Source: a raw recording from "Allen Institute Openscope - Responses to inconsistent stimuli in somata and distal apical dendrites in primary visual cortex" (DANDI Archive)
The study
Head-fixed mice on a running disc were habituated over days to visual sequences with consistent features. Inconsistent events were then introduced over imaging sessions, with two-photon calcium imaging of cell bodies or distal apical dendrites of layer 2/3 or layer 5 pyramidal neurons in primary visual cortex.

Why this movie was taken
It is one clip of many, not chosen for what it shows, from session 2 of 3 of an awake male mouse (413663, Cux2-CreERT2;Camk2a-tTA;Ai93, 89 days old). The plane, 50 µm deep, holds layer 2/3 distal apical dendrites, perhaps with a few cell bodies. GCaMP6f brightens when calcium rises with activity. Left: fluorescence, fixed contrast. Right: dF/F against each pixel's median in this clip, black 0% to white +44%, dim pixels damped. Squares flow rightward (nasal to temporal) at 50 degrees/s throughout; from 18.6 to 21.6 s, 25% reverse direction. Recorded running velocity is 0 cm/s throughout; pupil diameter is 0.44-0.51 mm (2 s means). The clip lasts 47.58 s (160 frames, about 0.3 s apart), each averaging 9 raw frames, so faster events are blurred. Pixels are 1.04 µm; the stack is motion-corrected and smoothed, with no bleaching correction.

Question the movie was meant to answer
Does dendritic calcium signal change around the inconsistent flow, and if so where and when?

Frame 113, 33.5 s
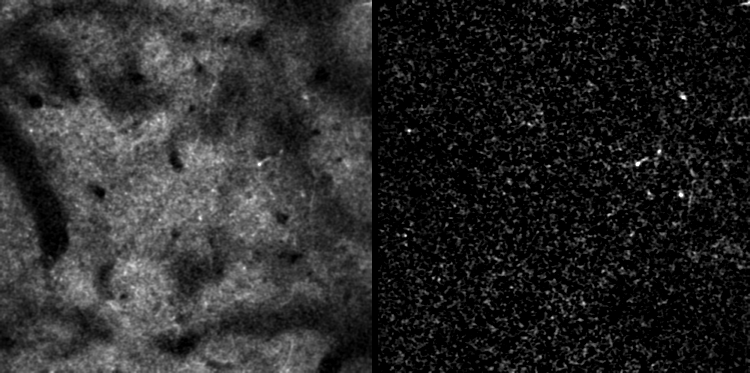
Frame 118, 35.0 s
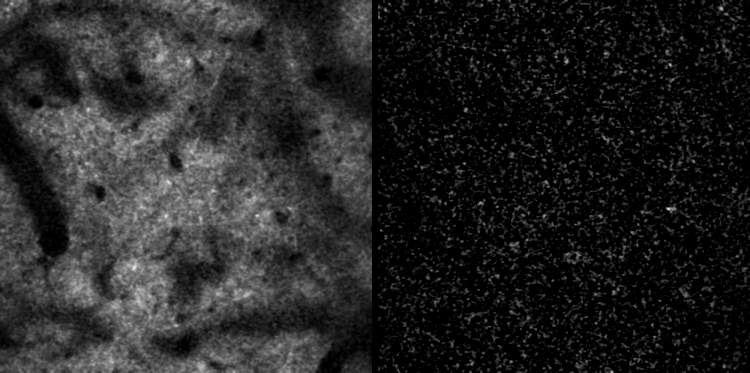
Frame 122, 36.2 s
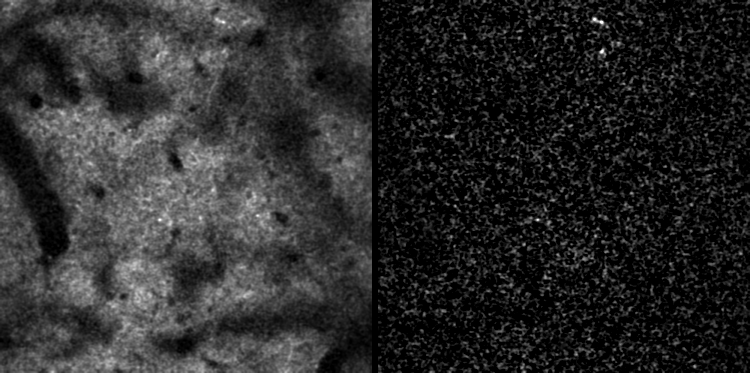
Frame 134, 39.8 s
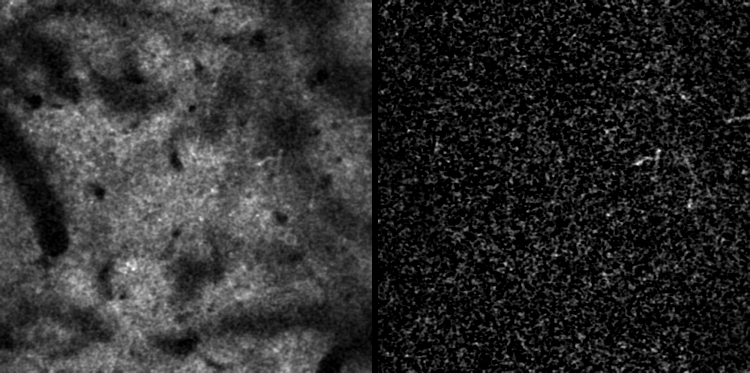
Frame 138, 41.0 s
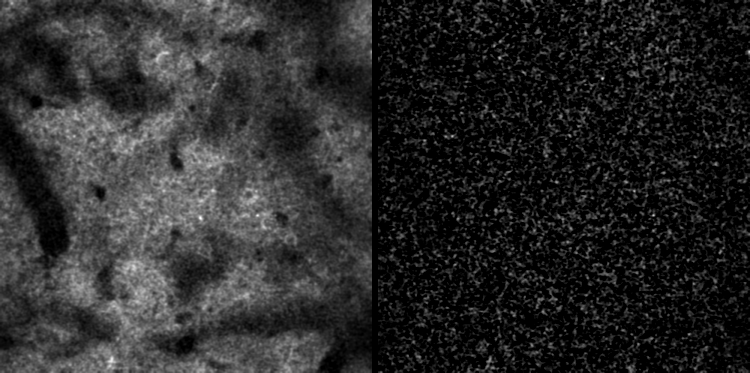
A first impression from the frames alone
One tuft set fires four times about 3.0 s apart, with later firings weaker, then stops. The notes place this set at 33.8, 36.8, 39.8-40.1 and 42.8 s, which is every 10 frames. It was not reported in the first 33 s, and no fifth firing is noted near 45.8 s. The second event was at least as strong as the first, the third about half, the fourth weak. The notes record the recurrence but not its regularity. Guesses: a slow burst rhythm with adaptation, or a flow pattern that re-enters the receptive field. At 50 degrees/s, 3 s is about 150 degrees of travel, so squares that wrap around a wide display could repeat at such an interval; the background does not say whether they do. The close pair at 32.3, 35.6-35.9 and 38.3-38.6 s is loosely similar. Three intervals are few and time is sampled at 0.3 s, so chance is a real alternative.

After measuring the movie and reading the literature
Four roughly even dendrite flashes, probably chance spacing
One co-active set of nerve-cell branches in mouse visual cortex lit up four times about three seconds apart, but the same branches showed that spacing in only 1 of 9 intervals in a clip from the day before, so chance is the likeliest, though not proven, explanation.

Layer 2/3 pyramidal neurons send an apical tuft into layer 1, and when such a cell is strongly active its branches can brighten together. The reader saw one such set light up four times, about 3 s apart, late in a clip of steady flow with the mouse at rest.

What cannot be tested comes first. Eye position, logged square positions and the full-rate session are not available, and there is no second rest clip of this tree. The cause is therefore open.

The events are real, 4 of 4. A bent segment, a thin branch, a straight piece at the margin and a bead brighten together at frames 113-115, 124, 134-136 and 144. Later frames alone return the same branching shape, and movement is negligible. The description needs trimming: intervals are 3.00, 3.26 and 2.82 s, integrated size does not fall steadily (17.3, 8.8, 11.9, 5.7), and a weak, ambiguous event occurs at 2.1 s beside a firing neighbour. Averaging nine raw frames blurs timing, so the evenness is known only loosely (CV 0.02-0.11).

Is the spacing meaningful? Alone, random placing of the inner events matches it in 1-3% of draws. But it was chosen after looking. Of 258 runs of four in six movies, 1 is this even; uniform placing expects about 3, and 0.25 in this movie. That null overstates chance, expecting 10.6 runs at a looser cut where 3 are seen, so the survey supports chance only moderately.

The same tree on the previous day is more telling. Its template matches frames there at up to 0.44, displaced templates at most 0.10. Only 1 of 9 intervals is near 3 s, with no fitting period (P = 0.84). So in that clip it kept no 3 s clock. The mouse was running, so a rest-only rhythm survives.

A stimulus account is attractive, since a screen about 138 degrees wide (my estimate) is crossed in just under 3 s. Population similarity folded at 10 frames ranks high in 2 of 5 flow movies, this one included, and low or middling in 3; the Gabor control ranks first. The tree was silent at earlier phase-matched frames, though the weak early event fits a 10.54-frame lattice. This remains open.

The source papers give stimulus-aligned averages, with no inter-event timing in the passages read. Widespread tuft transients are known in V1 layer 5 (PMC6974354). 

I conclude that this is ordinary repeated co-activity with a chance regular run, about 70% likely. Seen: the events, the approximate spacing, the irregular day before. Inferred: one neuron, and chance. The claim covers one set in one animal.

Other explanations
1. Flow pattern re-entering the field (about 12%). For: the screen is 24 inches at 10 cm, about 138 degrees wide by my geometry (assumed ~52 cm width), crossed in about 2.8-2.9 s. Folding population similarity at 10 frames ranks on-phase 2nd of 10 here and 1st of 10 in flow movie 848. Frame 8 fits a 10.54-frame lattice with the four. Against: on-phase ranks 8th, 5th and 9th of 10 in flow movies 851, 881, 839, so 2 of 5 flow movies rank high; the Gabor movie, with a real 5-frame cycle, ranks 1st of 5 and 1st of 10, so the test can find a cycle, but rank alone is weak and scores are tiny. Direct lag-10 similarity outside the set is 0.001 here. The tree is silent at frames 4-104 in steps of 10 and at 154 (-0.9 to 0.8). The passages read do not say whether squares wrap. The test needed, logged square positions, cannot be run.
2. Slow intrinsic rhythm with adaptation, confined to rest (about 11%). For: even spacing, lower later peaks. Against: integrals are not monotonic; abrupt start and stop; irregular the day before (confounded by running). Needed: more rest data for this tree.
3. Eye movements or small arousal steps (about 6%). For: saccades are frequent; 33.5% come within 2 s of the previous one. Against: only a small fraction of superficial L2/3 neurons respond to saccades; global brightness has no 10-frame peak (-0.08). Eye position is not available; 2 s pupil means cannot resolve it.
4. Motion, focus, display or averaging artefact (about 1%): argued against by shifts, stable pattern and branch-specific shape.

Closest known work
PMC6974354 (opened) is nearest: apical tufts of L5 neurons in awake mouse V1 show widespread, highly correlated calcium transients across branches (r = 0.92 in siblings). Same: branches of one tuft light together, repeatedly. Differs: L5 not L2/3; no fixed interval in the passages read. What is left as new is only the four-event spacing in one set, which is not established as more than chance.
PMC10192216 (opened): source data; no interval analysis in passages read.
PMC10860604 (opened): same data, stimulus-aligned averages; no interval analysis in passages read.
PMC10506534 (opened): V1 saccade responses; a rival driver, not testable here.
PMC10070758 (abstract only): ~0.4 Hz rhythm in awake rat prefrontal cortex and locus coeruleus; similar time scale, different species, area and signal.
Eight searches showed no title or opening reporting L2/3 tuft firing at a fixed ~3 s interval.

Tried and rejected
The lag 9-11 pair count was high here (18 against 5.8), in the direction of a rhythm, but one tree had been split into several components, so not used. A first run survey wrongly dropped this set in duplicate merging; the repeat changed the merging and lowered the event threshold from 4.5 to 3.8; a check recovers the set at both thresholds. Raw population autocorrelation barely shows the Gabor cycle; the folded version ranks it first. Bumps at lags 56-60 in several movies were not pursued. In an early survey movie 848 had many pairs at lags 20-21 (9 and 12), possibly also split components; not pursued. The 'loosely similar' close pair gives 109.0, 120.6, 129.8, 154.4 as a run of four, CV 0.449; its first two intervals (11.6, 9.2 frames) are near 10.

